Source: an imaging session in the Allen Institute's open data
# Five minutes of newness in the inhibitory cells of visual cortex

When a mouse was shown a new set of pictures, one in six of the inhibitory neurons imaged in its primary visual cortex became intensely active. These cells were commonest near the brain's surface. They stepped up again as each picture made its first appearance, and much less when a picture came back. They largely settled within minutes, while a second, larger set of inhibitory cells reversed its response to a missing picture, from falling to rising. Differences that are usually described between whole sessions of novel and familiar pictures thus had a counterpart inside the first quarter of an hour.

Then, after 21 minutes, the mouse stopped working, while the pictures carried on for another 39. That accident shows how much of these cells' response to pictures and gaps needs a participating animal. Rather little of it does.

## The circuit and the experiment

Cortical inhibition comes from several families of neurons. Parvalbumin cells inhibit the cell bodies of excitatory neurons, and somatostatin cells inhibit their dendrites. VIP cells mainly inhibit other inhibitory cells, and so can release excitatory neurons. Layer 1, the outermost layer, has its own inhibitory cells, which sit among inputs from other cortical areas and the thalamus.

In this six-month-old male mouse, the calcium indicator jGCaMP8s was expressed in inhibitory neurons regardless of family. The session follows 582 of them in eight planes from 34 to 321 µm deep, spanning roughly layers 1 to 3, each plane imaged 9.5 times a second. No cell's family is known, so the group names below describe activity only. Activity is given as ΔF/F, the fractional rise in fluorescence, where 1.0 is a doubling.

The mouse, head-fixed on a wheel, watched a natural picture flash for a quarter of a second every three quarters of a second. It earned water by licking when the picture changed to another of a set of eight, after five opening changes that were rewarded automatically. On 173 occasions a flash was left out. The hour of pictures had five minutes of grey screen on either side, and a short natural film played ten times at the end. This is the stage of training at which the learned pictures are swapped for a new set. No learned pictures were mixed in, so the recording cannot separate true novelty from a picture's first showing of the day.

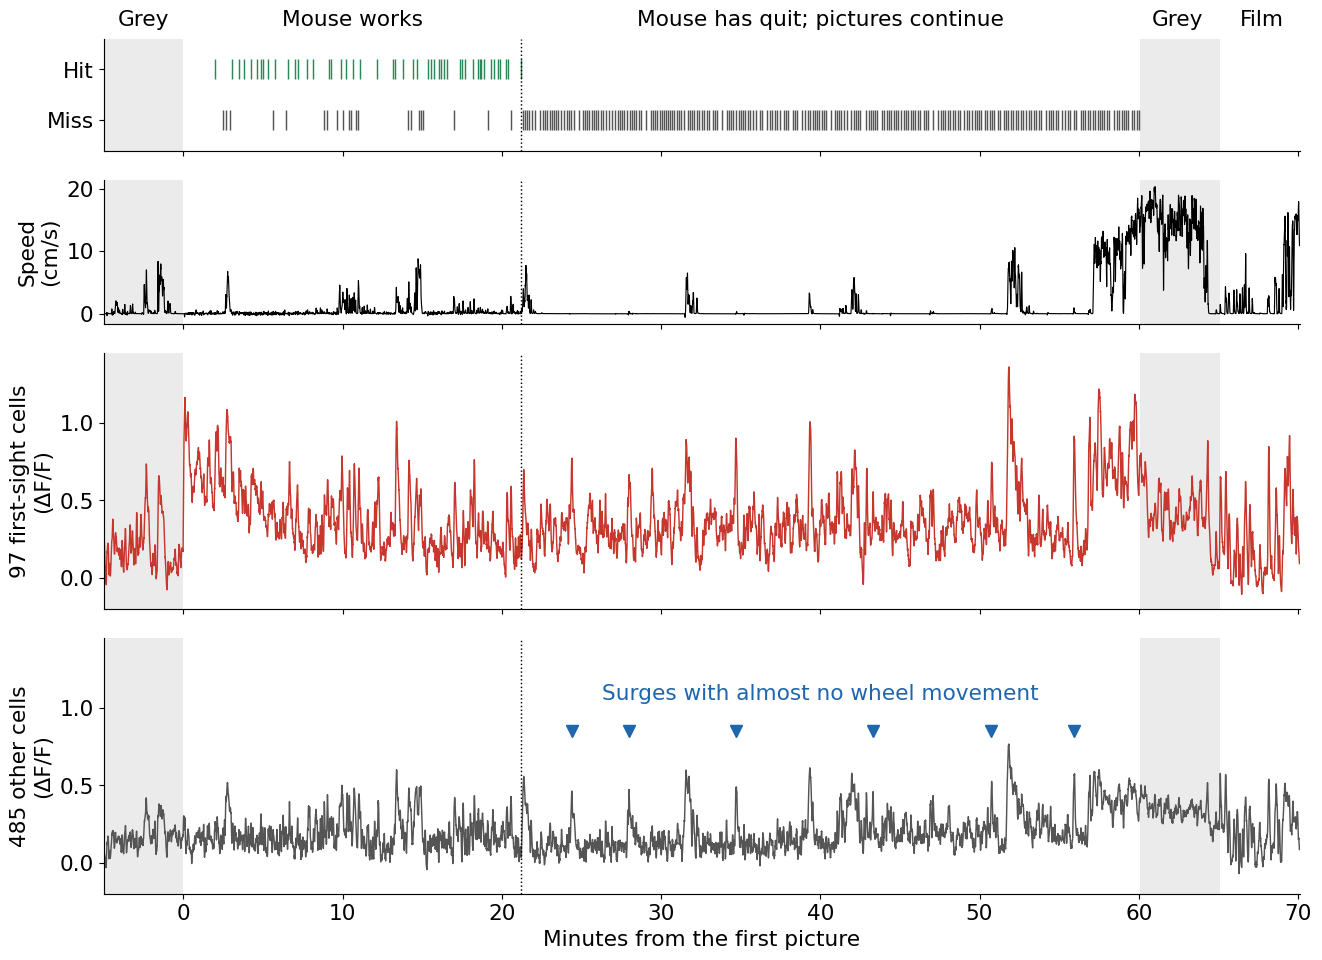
For 21 minutes the mouse reported 49 of 70 changes, while licking at about 15% of comparable unchanged flashes. After the dotted line it ignored all 232 remaining changes. Apart from a few short bouts of movement it sat still until minute 57, and then ran. The lower traces separate the cells roused by the first picture from the rest.

## Cells near the surface mark each picture's first appearance

Ninety-seven cells (17%) rose by more than 0.5 during the first eight seconds of the first picture. Call them first-sight cells. They are the upper tail of a continuous distribution, and they made up 25% of the cells in the top three planes (34–113 µm) but 11% in the bottom three (231–321 µm).

Their mean activity was 0.15 at rest on the grey screen and 0.67 over the remainder of the first two minutes. It then sank, with a time constant of about five minutes, to 0.25 by minutes 15–21. The other 485 cells hardly moved, averaging 0.14, 0.15 and 0.17 in the same periods. The decline was not a loss of interest, since the mouse kept licking at least as often.

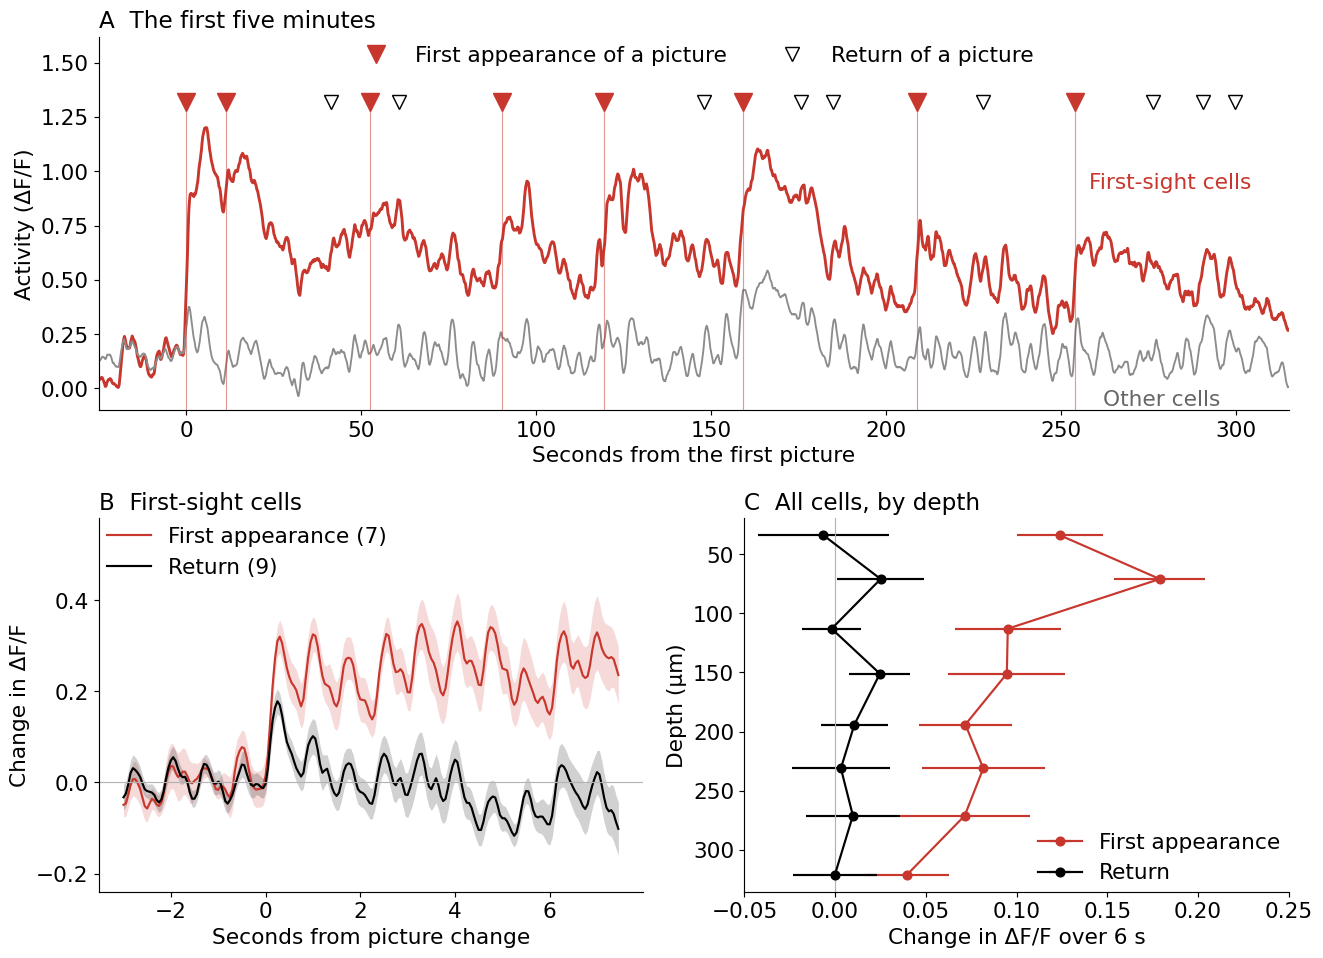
The decline was not smooth (panel A). The other seven pictures were introduced one by one over about four minutes, and the first five minutes also held nine returns to pictures already shown. These events played no part in picking the cells. A first appearance lifted the first-sight cells by 0.24, averaged over the next six seconds, whereas these returns lifted them by 0.00 (panel B; p = 0.0006 against shuffled labels). A return's brief response was gone within about two flashes. The difference was already present on the first flash, 0.26 against 0.15, before the mouse would normally lick.

The rest of the population showed at most a weak version of this, 0.07 against 0.01 (p = 0.10). Across all cells, the advantage of a first appearance was twice as large in the top three planes as in the bottom three, 0.13 against 0.06 (panel C).

Reward and running do not account for it. Among rewarded changes alone, which excludes the one first appearance when the mouse ran, the steps were 0.21 and 0.00. Nor is it stray light from the surrounding mesh of axons and dendrites, the neuropil, which brightened by 4% when the cell bodies brightened by 12%.

Two things limit the reading. First, the early returns often came while activity was falling back from a new picture, which flatters the contrast. The 59 returns in minutes 5–21 did lift the first-sight cells, by 0.09, though hardly more than they lifted other cells (0.07). With elapsed time, picture identity, reward, running and the other cells' activity allowed for, the extra activity at a first appearance is 0.10 ± 0.04. Much of the early elevation is therefore probably a general state that fades with time. Second, these cells are not dedicated to novelty. When the mouse ran in the last minutes of the pictures they reached 0.79, more than they had sustained at the start. Running in front of a grey screen brought them to only 0.45.

A plausible mechanism is that these cells combine visual drive with a signal of alertness, and that either an unfamiliar picture or running can supply the second. VIP cells are known to be driven by novel pictures in this task (Garrett et al., 2020, eLife). Layer 1 cells are also candidates, given the depth. In auditory cortex they give prolonged, experience-dependent inhibition to the top dendrites of excitatory neurons (Abs et al., 2018, Neuron). The two identities would have roughly opposite consequences for those dendrites, and this recording cannot choose between them.

## The response to a missing picture reverses within minutes

In the later part of the session, an omitted flash split the population. In 216 cells (37%), activity began to climb at about the moment the picture was due and kept climbing until the next one arrived. In 115 cells (20%) it fell, as expected of cells deprived of their stimulus. Call these ramp cells and dip cells. Ramp cells occurred at every depth. They overlapped little with the first-sight cells, with 29 cells in both groups where chance would give 36.

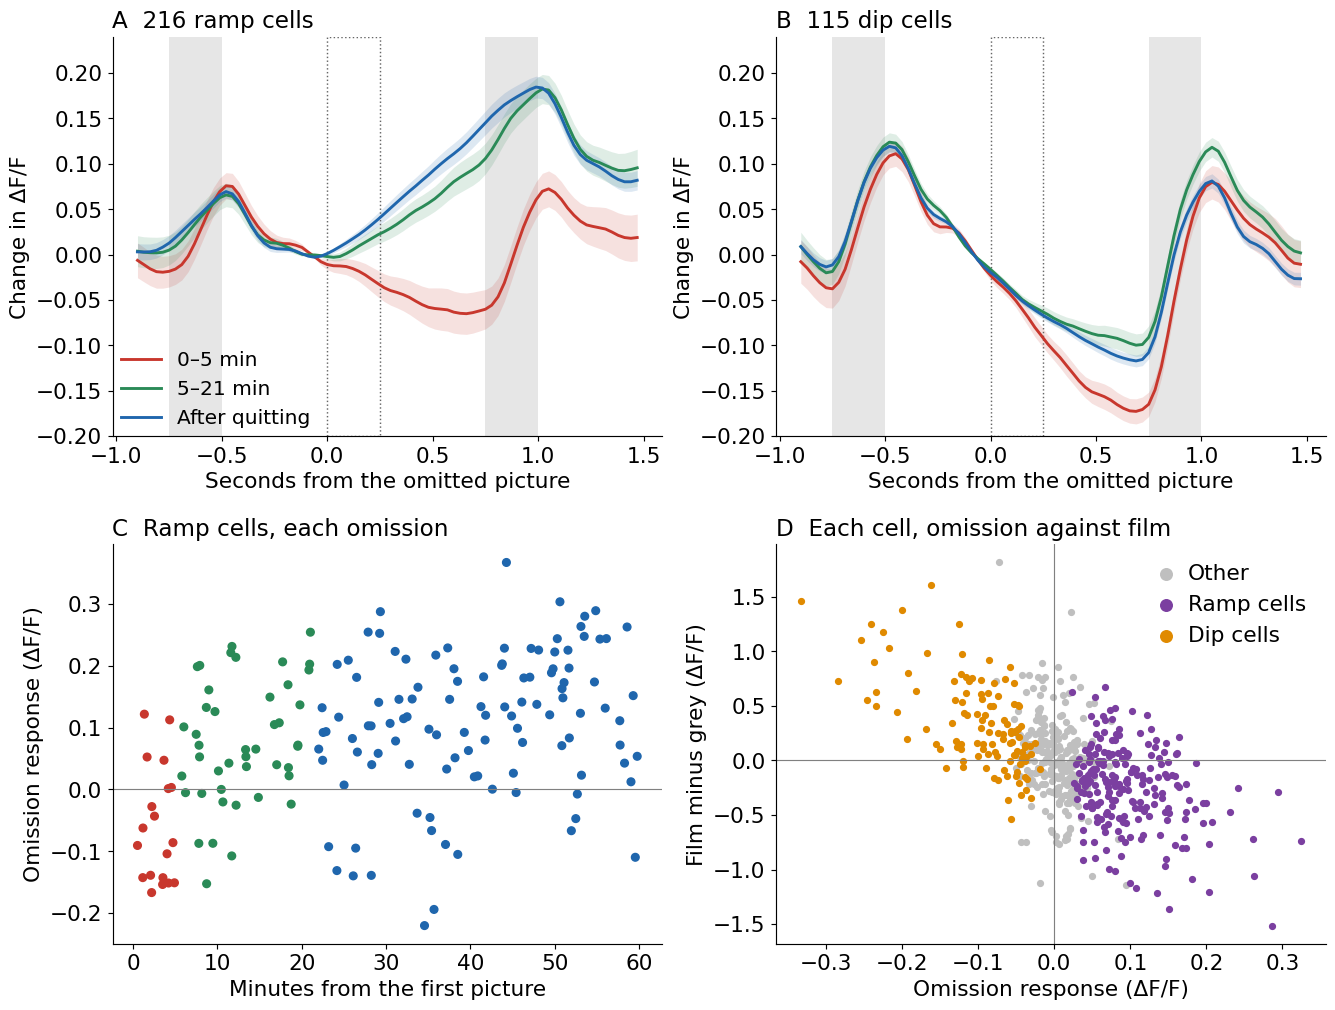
Both groups were identified after the mouse had quit, so their earlier behaviour is independent evidence. In panels A and B, grey bars are pictures and the dotted box is the missing one. During the first five minutes the future ramp cells fell by 0.06 across the gap, and rose on only 6 of 19 omissions. Between minutes 5 and 21, with the mouse still working, they rose by 0.08, and did so on 34 of 44 omissions. After the mouse quit they rose by 0.11. The five-minute boundary was drawn by eye, but ramp size grew over the working period regardless, mostly early on (panel C; rank correlation 0.53, p < 0.0001).

The reversal held for the few omissions without licking or appreciable wheel movement, going from −0.05 to +0.09. The cells had no further to fall early on, starting from 0.19 against 0.24, and the reversal survived complete removal of the neuropil signal. The shift was not confined to ramp cells, however. The neuropil reversed as well, the dip cells' fall shrank from 0.16 to 0.09, and the remaining cells' fall of 0.10 vanished.

The ramp cells' response to the picture changed too. In the first five minutes a flash excited them: they rose by 0.05 in its first 0.3 seconds, and fell by 0.03 if it was missing. Afterwards they rose about equally with or without it, by 0.04 and 0.03. The flash's main effect was now to cut their climb short, about 0.3 seconds after it began.

Garrett and colleagues found much the same contrast in VIP cells, between sessions. Novel pictures excited those cells and omissions did little, whereas among familiar pictures they ramped up until a flash suppressed them. Here the second pattern emerged among supposedly novel pictures after only a few hundred flashes.

One guess is that the first-sight cells hold the ramp cells down and release them as they fade. The time courses fit, but after five minutes first-sight activity predicted the next ramp only weakly (rank correlation −0.20), and no better than other cells' activity did. The reversal might also occur at the start of any session, whatever the pictures.

## The cells that rise in a gap are suppressed by a film

A ramp looks like an expectation that the picture is overdue. The film suggests a plainer account. Compared with the grey screen just before it, the film lowered activity by more than 0.2 in 152 cells (26%) and raised it by as much in 77 (13%). These cells did so whether the mouse was running or still. During running, the suppressed cells lost 0.52 on average and the excited cells gained 0.69.

A cell's response to omissions predicted which way it would go (panel D above; rank correlation −0.55). Of the 152 suppressed cells, 103 were ramp cells and 2 were dip cells. Of the 77 excited cells, 43 were dip cells and 5 were ramp cells. In the most superficial plane the film suppressed 29 of 65 cells and excited none by this standard.

That grey screen was a high baseline, however, perhaps because its only still moments followed seven minutes of running. Against the grey screen that opened the session, suppressed and excited cells were about equally common, 73 and 63, while the link to omissions held (−0.48).

Ramp cells are therefore mostly cells that sustained visual input holds down. Each flash probably inhibits them after a short delay, and an omission lets that inhibition wear off. The arrangement resembles the known antagonism between somatostatin cells, which prefer strong stimuli, and VIP cells, which prefer weak ones (Millman et al., 2020, eLife). It also agrees with evidence that ramps in passively stimulated mice reflect relaxation from the last stimulus, not prediction of the next (Huang et al., 2026, Science Advances). A predictive part is not excluded here, because the rhythm of the flashes never varied. But the ramp persisted in a mouse that had stopped seeking reward.

## In the resting mouse, most inhibitory cells surge together

Running raised activity by more than 0.1 in 72% of the cells and lowered it by that much in 3%. Yet the same pattern could appear without running. During the 36 mostly quiet minutes after the mouse quit, mean activity rose twelve times from its usual 0.18 to above 0.5. The first five surges came 182 to 216 seconds apart, but later ones were irregular.

Half of the surges came with a bout of walking or running. In the other six, marked in the first figure, the wheel moved less than 5 cm in 25 seconds, although in five of them it twitched near the peak. These surges peaked at 0.58, a level comparable to the 0.49 of sustained running, and they recruited 83% of the cells. The cells most raised by running were the ones most raised by a surge (correlation 0.72). Most cells fell halfway back within about four seconds.

The surges are probably brief arousals, carried by a widely broadcast modulator such as acetylcholine or noradrenaline. Inhibitory subtypes differ in their acetylcholine receptors in a way that tracks their modulation by brain state (Bugeon et al., 2022, Nature), which could explain why the same cells answer to both surges and running. No pupil or face measurements were available to tell arousal from fidgeting or grooming.

## Busy inhibitory cells foretold a miss

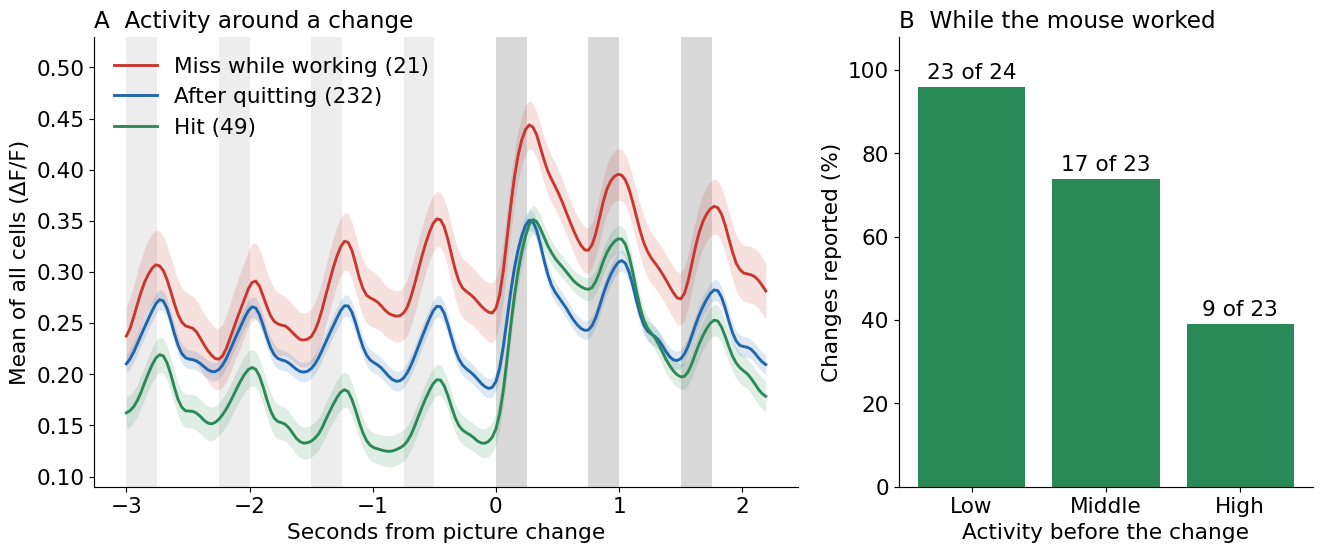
While the mouse was working, the state of the population before a change predicted whether the change would be reported. In the preceding 1.5 seconds, mean activity was 0.15 before hits and 0.29 before misses (panel A), and 91% of the cells differed in that direction. The mouse caught 23 of 24 changes that arrived when activity was in its lowest third, and 9 of 23 in the highest third (panel B).

Given one hit and one miss at random, the miss had the higher prior activity 84% of the time. Sliding the sequence of outcomes in time never gave more than 67%. Wheel movement alone also gave 67%, so restlessness is part of the story. But the figure stayed at 83% among the 48 trials on which the wheel was nearly still.

Inhibition does not seem to have blocked the picture. The cells' response to the change was 0.16 on hits and 0.14 on misses, not reliably different, against about 0.05 for a repeated picture. Their pattern of activity identified the new picture on 20 of the 21 misses.

Even quitting made only a modest difference. The change response fell by about a fifth, to 0.13. The population distinguished a change from the preceding repeat on 88% of held-out flashes after quitting, compared with 92% before. Activity before these ignored changes, at 0.22, lay between the levels for hits and misses, so quitting was not simply a prolonged high state.

The likeliest reading is that high inhibitory activity is a symptom of a restless state in which the mouse does not act on what its cortex has registered. Mice are known to perform best at intermediate levels of pupil size and movement (Hulsey et al., 2024, Cell Reports). Excitatory cells were not recorded, so an effect on their output remains open.

## Each flash recruits most cells, in a consistent order

Beneath these slow changes, the visual response was dense. Activity rose during repeated flashes in 549 cells (94%), typically by only 0.05, or half that with all neuropil light removed. But ramp cells were climbing anyway. About two-thirds of all cells rose reliably more with a flash than without one, including only three in ten ramp cells. On a sparseness scale where 0 means equal responses to all pictures and 1 means a response to only one, the median was 0.23.

Broad tuning still carried information. In 86% of cells the response depended on the picture, and the population's response to a single held-out flash identified the picture 86% of the time, where chance is 12.5%. The extra response to a change, present in 87% of cells, lasted for one flash in the population average. This is what adaptation of picture-specific inputs would produce.

Activity was also dense in time. The median cell produced about five large calcium transients a minute, each about 0.7 high and 1.2 seconds wide. They probably reflect bouts of faster firing, not single spikes. Only eight cells were mostly silent with rare large events. Some 89% of cell pairs rose and fell together, with a median correlation of 0.25, a third less with all neuropil light removed.

Among 421 cells with a clear rise to the flash, the time to half of the peak had a median of 133 ms, and the middle 80% spanned 73 to 194 ms. The order was highly repeatable across separate sets of flashes (rank correlation 0.88) and showed no steady progression with depth. First-sight cells (111 ms) and dip cells (118 ms) led, and may receive the most direct visual drive. Ramp cells came later (159 ms), but their rise is largely the start of a ramp, not a slow answer to the picture. These times include the lag of the calcium signal.

## What this session adds

In this one mouse, inhibition in the upper layers of visual cortex carried several signals on different clocks. A broad visual response lasted a fraction of a second and survived the animal's loss of interest. A shared state lasted seconds and, while the mouse worked, predicted its misses. Over minutes, a mainly superficial group marked new pictures and then faded, while cells that prefer a blank screen began to rise in the gaps.

The last of these is the most distinctive result and rests on the fewest events: seven first appearances and nineteen early omissions. If it holds in other animals, and not with familiar pictures, then a session of "novel" pictures contains at least two states of the inhibitory circuit, and the one most deserving of the name lasts only about five to ten minutes.

